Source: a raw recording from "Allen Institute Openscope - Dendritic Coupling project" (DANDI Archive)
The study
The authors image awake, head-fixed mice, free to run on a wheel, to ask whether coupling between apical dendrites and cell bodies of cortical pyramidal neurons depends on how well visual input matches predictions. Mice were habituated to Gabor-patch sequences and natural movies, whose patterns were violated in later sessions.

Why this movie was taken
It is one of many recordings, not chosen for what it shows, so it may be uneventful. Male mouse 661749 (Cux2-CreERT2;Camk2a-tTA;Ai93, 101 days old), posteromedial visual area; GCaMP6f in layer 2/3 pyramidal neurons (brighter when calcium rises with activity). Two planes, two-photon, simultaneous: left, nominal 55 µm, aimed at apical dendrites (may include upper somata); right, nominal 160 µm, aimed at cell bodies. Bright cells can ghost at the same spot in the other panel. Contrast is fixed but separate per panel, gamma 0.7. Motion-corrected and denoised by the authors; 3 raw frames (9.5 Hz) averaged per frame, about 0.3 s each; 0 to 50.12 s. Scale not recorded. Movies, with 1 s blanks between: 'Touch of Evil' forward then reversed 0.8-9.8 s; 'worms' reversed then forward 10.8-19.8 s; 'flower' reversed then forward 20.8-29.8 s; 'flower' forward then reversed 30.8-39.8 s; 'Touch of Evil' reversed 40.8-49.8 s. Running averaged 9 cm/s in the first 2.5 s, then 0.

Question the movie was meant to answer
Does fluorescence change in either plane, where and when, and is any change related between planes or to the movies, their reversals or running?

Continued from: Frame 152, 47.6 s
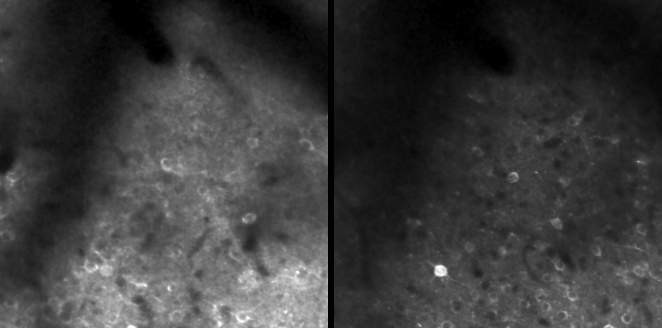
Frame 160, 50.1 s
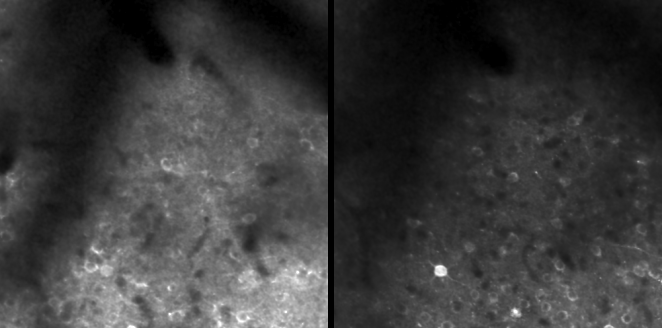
Layer 2/3 ends the recording with a few small events as the repeat of reversed 'Touch of Evil' finishes. The rounder deep soma brightening at 47.6 s is intense at 47.9 s, a modest partial ring by 48.5 s, and rises weakly again at 49.2 s, a smaller second event as it also had, more strongly, at 8.8 s. Its upper layer 2 partner peaks weakly at 47.9 and 48.9 s. The upper layer 2 soma beside the dark vessel falls to a faint ring by 48.5 s, while the deep neuron that burst at 45.7 s slowly clears its remaining calcium.

The upper layer 2 soma that flared at 14.8 s climbs from 48.9 s and is clearly bright at 49.8–50.1 s, with no deep match, so it was firing before clip offset. A small, irregular deep profile lights at 49.8 s and is brighter at 50.1 s, when a beaded neurite at the field's edge also lights. Each has a shallow companion rising in the same frame, about a cell's width to the same side: a punctum on a ring cell beside the profile, and a short wavy process beside the neurite. The deep plane is dark under both companions, so they are not simple ghosts. They could be slanting processes of the same cells or neighbours with shared input; two pairs seen once, with no visible continuity, cannot decide. Offset drive is possible for the neurites, which light just after 49.8 s.

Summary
Layer 2/3 pyramidal neurons combine input onto their somata and basal dendrites with contextual input onto apical dendrites; spikes admit calcium, which GCaMP6f reports. Here most cells stayed near baseline while a few neurons fired repeated, probable bursts. One deep neuron flared at 1.6, 6.0, 40.3 and 45.7 s, a rounder one at 0.9, 7.9, 8.8, 18.0 and 47.9 s, and a third at 11.0 and 17.0 s. At 6.0 and 45.7 s proximal dendrites lit too and faded before their soma, which suits back-propagating spikes followed by faster clearance in thin processes.

Upper layer 2 somata fired at 14.8 and 49.8, 18.0–18.3, about 25–27, 19.2, 29.6 and 35.0–36.6 (one cell), and 47.0–47.6 s. A branched shallow dendrite was active at 23.6–24.3 s and again at 33.4–35.0 s. One very bright deep neuron fluctuated throughout, strongest at 31.5 s. Neuropil in both planes dimmed by about 3% over the first 10 s, then held steady. No population-wide response appeared.

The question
The movie answers this partly. Fluorescence clearly changes in both planes, in single somata, dendrites and puncta.

The best sign of a link to the movies is a repeat. During the presumed reversed half of 'Touch of Evil' (from 5.3 s) and the same part of its fully reversed showing (from 45.3 s), one deep neuron, then a small deep ring, then the rounder deep neuron with an upper layer 2 partner fired in the same order and within about 0.3 s of the same times. This pair of half-clips resembled each other more than any other pair, more than expected from shuffled timing (about 1 in 1,000). It suggests responses to image content, as in other movie studies (PMC8397750), but it is two passes, found after the fact, and the same cells also fired elsewhere. No consistent response follows clip onsets, midpoint reversals (35.3–35.9 s is the clearest test) or offsets. Running occurred only in the first 2.5 s, so it cannot explain later events; the early neuropil dimming may reflect falling arousal, but one stop cannot show it.

Between planes, the shallow soma-shaped patches matching deep bursts (6.0, 11.0, 45.7 s) are probably ghosts. The rounder deep soma and an upper layer 2 soma lying well to its side rose together at 7.9, 8.8, 17.7–18.3 and 47.6–47.9 s, which indicates shared drive between two cells. Coupling of dendrite and soma in one cell is not shown. The main candidate is the short shallow process that brightens with the intensely bright neuron at 18.9 and 31.2–31.8 s; two offset pairs at 49.8–50.1 s are weaker ones. No continuity is visible in any.

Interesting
1. The branched shallow dendrite lit along its trunk and fork twice, about 10 s apart (23.6–24.3, 33.4–35.0 s), each time about 3 s into 'flower', but with play in opposite directions, so the images probably differed. This could be back-propagation or a regenerative dendritic event. I am confident that connected branches were active, but unsure of the cause. Faster imaging, tracing to the soma and repeated clips would test it.

2. The intensely bright deep neuron has filled-looking cytoplasm and nucleus, yet its signal rises and falls (14.5–14.8, 18.9, 21.1, 31.5, 38.8 s). A recording from the same animal 19 days later shows a similarly filled soma with dendrites at the matching place, still making discrete rises, so it is probably a lasting, functional cell. It may be unusually active or overexpress indicator; the fluctuations are fairly certain, the cause is not. Unsaturated imaging, histology and targeted recording could separate these.

3. The repeated firing order in reversed 'Touch of Evil' would be convincing if it held over more showings. Forward showings of the same images would tell whether these cells follow content or direction of play.

